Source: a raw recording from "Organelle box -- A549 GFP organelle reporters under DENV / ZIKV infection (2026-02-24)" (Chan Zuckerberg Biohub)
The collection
Live A549 human lung adenocarcinoma cells, each well carrying one GFP-tagged organelle marker, were imaged in 3D every 6 hours on a spinning-disk confocal in two uninfected replicate wells, a Dengue-virus well and a Zika-virus well. For this marker there are 17 uninfected fields (wells A5, B5), 9 Dengue (C5) and 9 Zika (D5).

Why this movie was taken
It is one uninfected control field, from well B5, for comparison with the infected wells; it was not chosen for what it shows. Left: GFP-tagged RAB11A, a marker for recycling endosomes, as a maximum projection that may not span the cells' whole depth, reduced in size, with gamma 0.7 and fixed contrast; the brightest parts can saturate. Right: the same field in label-free phase, one plane, reconstructed from brightfield. Scale 0.352 µm per pixel. There are only 4 frames, at 0, 6, 12 and 18 h after the first; filming began a few hours after virus was added to the infected wells. Cells can move, divide or detach unseen between frames. Bleaching, drift and focus are uncorrected. Predicted nucleus and membrane channels are not shown. Fields of one well may overlap and are not independent replicates.

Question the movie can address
Without added virus, how do the RAB11A signal and the cells' number, shape and arrangement compare across 18 h?

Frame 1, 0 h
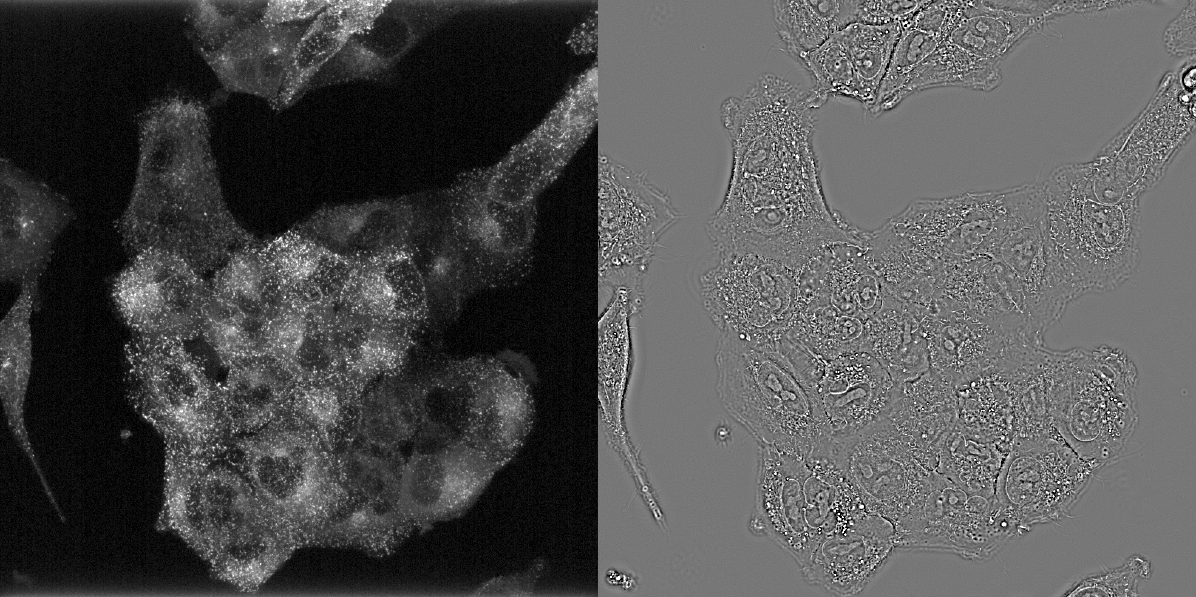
These uninfected A549 cells, epithelial cells from a lung adenocarcinoma, are sorting and returning membrane through recycling endosomes. RAB11A is a small GTPase that, in other work, in its GTP-bound form recruits effectors such as FIP proteins and myosin V. These move vesicles carrying receptors, integrins and junction proteins from a compartment near the centrosome to the plasma membrane. GFP-RAB11A reports where that pool sits, not how fast it turns over. The series asks how the pool and the cells change over 18 h without added virus, as a baseline for the Dengue and Zika wells.

The cells now form a cohesive, subconfluent island with free edges, flanked by other groups and a spindle-shaped cell extending a thin process; cells cover a little over half the field. Most look healthy: spread, with intact nuclei and clear nucleoli in phase. The cell protruding above the island already holds at least two nuclei, one with a single round nucleolus, and no boundary shows between them; one RAB11A patch lies in the middle, so they probably share a recycling compartment. RAB11A marks many separate puncta through the cytoplasm, with denser patches beside many nuclei, probably the pericentrosomal recycling compartment. Puncta also line some free margins, including the tip of that protruding cell, consistent with delivery toward the edge. Neighbours differ in brightness and in how punctate they are, probably from uneven expression; diffuse signal may include cytosolic RAB11A or out-of-focus vesicles.

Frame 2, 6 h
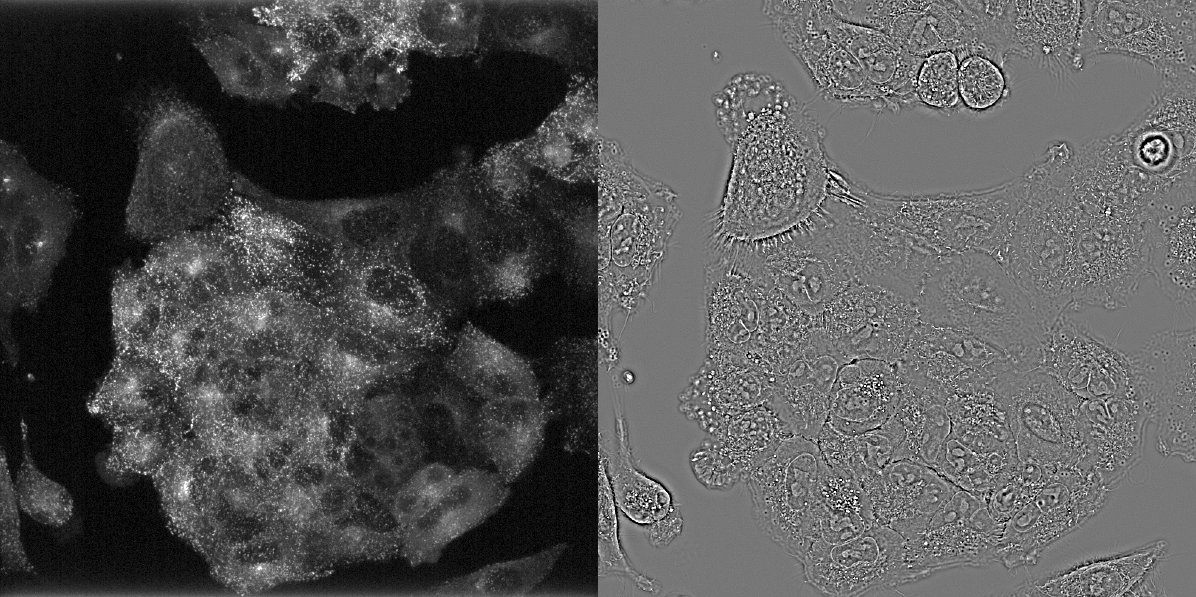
The epithelial cells have remodelled their contacts and edges while keeping a dispersed recycling pool. The island has spread into a rounder, more continuous sheet, and cells now cover about 70% of the field. A RAB11A-poor patch inside its left side, mostly thin cytoplasm at 0 h with only a small open corner, is now filled with puncta. Migration, spreading and division could all contribute, and 6 h sampling cannot separate them. The formerly broad multinucleate cell above the island has contracted along its base, leaving spiky strands, probably retraction fibres, while a frothy lobe covers its far end. Crowded granules hide its nuclei in phase. Its elongated outline, its one-sided retraction and its surviving central RAB11A patch favour a retracting cell over early mitotic rounding.

In the upper group, two rounded, touching cells are probably daughters of a recent division, though no division was captured. They are similarly dim, and each already has a RAB11A focus, as expected if each has gathered its own pericentrosomal pool.

RAB11A still marks scattered puncta and juxtanuclear patches. It also concentrates at a blebbed projection of the left margin and in short streaks between neighbours, consistent with recycling toward edges and contacts, though static images cannot show transport. There is no clear island-wide loss or collapse of the pool.

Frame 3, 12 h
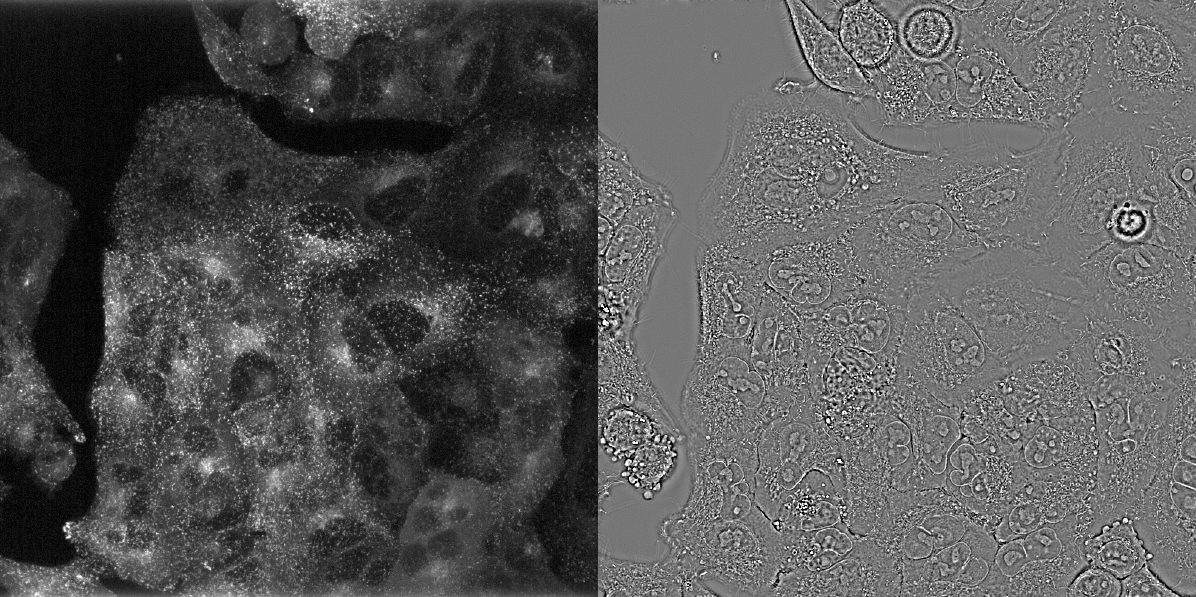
The epithelial cells have gone from separate groups toward a near-confluent sheet that covers some 83–90% of the field. The main island now joins its right-hand neighbours, its ragged left margin has straightened, and the space below the upper group has narrowed to a slit. Spreading, migration and division probably all contribute.

The cell contracting above the island at 6 h has respread into a broad, flat territory rejoined to the sheet. It is probably the same multinucleate cell seen at 0 h: it has the same dim, fine puncta and one central RAB11A patch, and one of its two or three nuclei again carries a single round nucleolus. It therefore seems to have retracted and recovered rather than divided.

In the upper group, two flat, adjacent cells, each with a RAB11A focus beside its nucleus, now lie where the rounded pair touched. This supports a recent division whose daughters have flattened. Two other rounded cells lie beside them, one with about twice the RAB11A signal of the earlier pair, so they are probably new; either could be in mitosis.

RAB11A still forms dispersed puncta and juxtanuclear patches, without clear collapse. It is concentrated at pointed free-edge tips of the island and its left neighbour, probably where vesicles gather during protrusion or retraction. Beside that neighbour, two touching, rounded, blebbed cells may be stressed or dying, even without added virus, or may be daughters late in cytokinesis.

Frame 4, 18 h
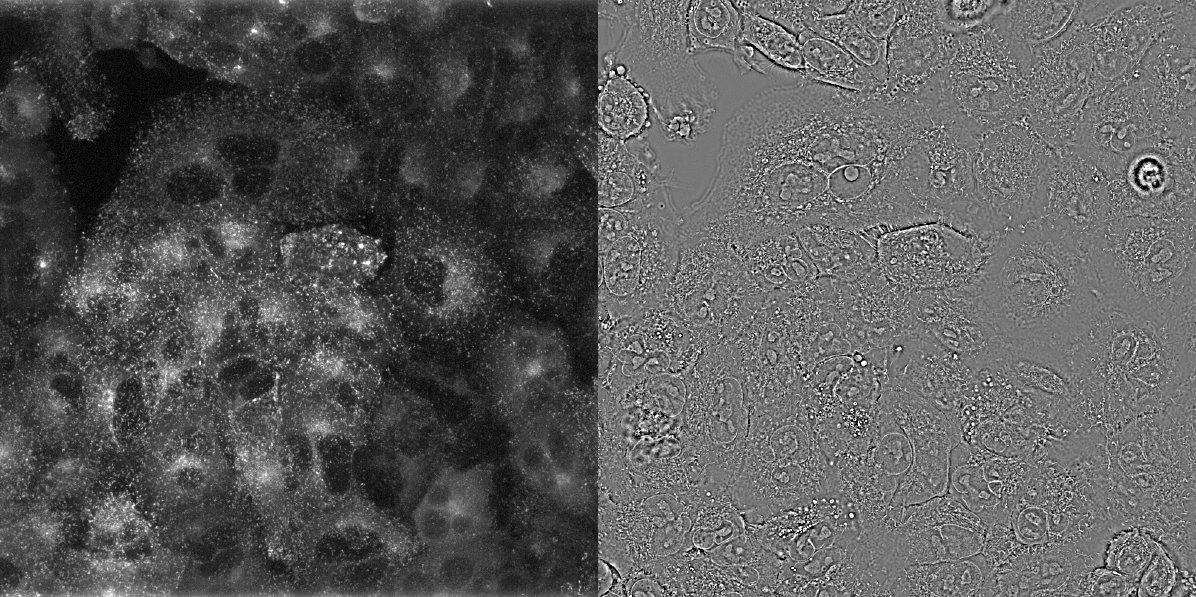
The epithelial cells have nearly completed a continuous sheet, covering about 96% of the field or more. The island has met its left neighbour along most of their facing margins, and the slit below the upper group has closed, leaving one wedge-shaped gap. Division probably contributed much of this: about 65 nuclei are visible, against about 38 at 0 h, roughly in step with the covered area. In other work A549 cells divide about every 21 h (PMC4964947), enough for such a rise, although cells entering from outside could add to it.

RAB11A is no longer concentrated at the two pointed tips that flanked the closed gap. A blebby tip facing the remaining wedge is beaded but far weaker than those tips were, and it is thick in phase, so it adds little support for a link with free edges. Short linear streaks inside the sheet may be tubules or vesicles lined up along contacts. Dispersed puncta and juxtanuclear patches persist, so the pool has not collapsed.

The broad cell beside the wedge shows three close nuclei, with matching RAB11A-poor areas and no clear boundary between them; one still has a single round nucleolus. It has thus stayed multinucleate since 0 h. Below it, an angular cell with sharp phase edges has probably contracted, from stress, early rounding or crowding, leaving fine strands like retraction fibres; its RAB11A spots are about twice as large as those of neighbours. A rounded, blebbed cell beside the wedge keeps a sharp RAB11A focus. Such variation belongs in the uninfected baseline.

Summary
Uninfected A549 cells grew and spread from separate groups into a nearly continuous sheet while keeping a dispersed recycling pool. In other work, GTP-bound RAB11A recruits FIP proteins and myosin V to return receptors, integrins and junction proteins to the surface, which could supply moving edges and new contacts. Here GFP-RAB11A shows only where that pool sits. At 0 h the island had free edges, with puncta through the cytoplasm and denser patches beside many nuclei, and a multinucleate cell protruded above it. By 6 h the island was rounder, that cell had contracted, leaving probable retraction fibres, and two rounded cells touched in the upper group. By 12 h the island had joined its right-hand neighbours, the multinucleate cell had respread, two flat cells lay where the rounded pair had been, and blebbing cells appeared at the left. By 18 h most gaps had closed, leaving one wedge. Puncta and juxtanuclear patches persisted throughout. Covered area and visible nuclei both rose 1.7- to 1.8-fold, so division probably drove much of the closure, with migration and spreading reshaping the edges; no division was captured.

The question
The movie answers it partly. Arrangement is clearest: cells cover about 53% of the field at 0 h, 67% at 6 h, 83% at 12 h and 96% at 18 h, judged from RAB11A signal. Three other uninfected fields, from both wells, also filled, although one reached only 77%. Visible nuclei rose from about 38 to 65 by hand count, with some overlapping or faint; entry from outside cannot be separated from division in one field. Cell shape varies, with contracted or rounded cells at 6 and 12 h and an angular one at 18 h, among mostly flat neighbours. All four frames show dispersed puncta and juxtanuclear patches, without an obvious collapse. Mean signal per covered area fell about 12%, and bright puncta per area about 24%, while their total rose as the sheet grew. Bleaching, focus, cell flattening and uneven expression prevent a reading of RAB11A amount. One field cannot define the baseline.

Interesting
1. The cell above the island is multinucleate at 0, 12 and 18 h, with one recognisable nucleus and one central RAB11A patch, although it contracted at 6 h. It probably retracted and respread without dividing. The extra nuclei predate filming and could reflect earlier failed cytokinesis, a process in which RAB11 and FIP3 act in other cells (PMC3310825), or fusion. Confidence is moderate to high that it is the same cell, low for its origin. Test: film every 5 minutes with membrane and histone markers, comparing GFP-RAB11A with untagged cells.

2. RAB11A concentrates at pointed or blebbed free-edge tips at 6 and 12 h, among the brightest 0.2% of the field, and no longer at the two 12 h sites once their gap closes. A tip beside the 18 h wedge is much weaker. Vesicles may feed protrusion or gather during retraction; thicker tips could also brighten the projection. Confidence is moderate for the pattern, low for its cause. Test: fast imaging with a membrane control, then RAB11A inhibition during gap closure.

3. The angular cell at 18 h carries RAB11A spots about twice as large in area as those of its neighbours. Endosomes may have clustered or enlarged during stress, extrusion or early rounding, or been compacted by cell shape. Confidence is moderate for the coarse spots, low for their cause. Test: follow such cells with early-endosome, mitotic and death markers.

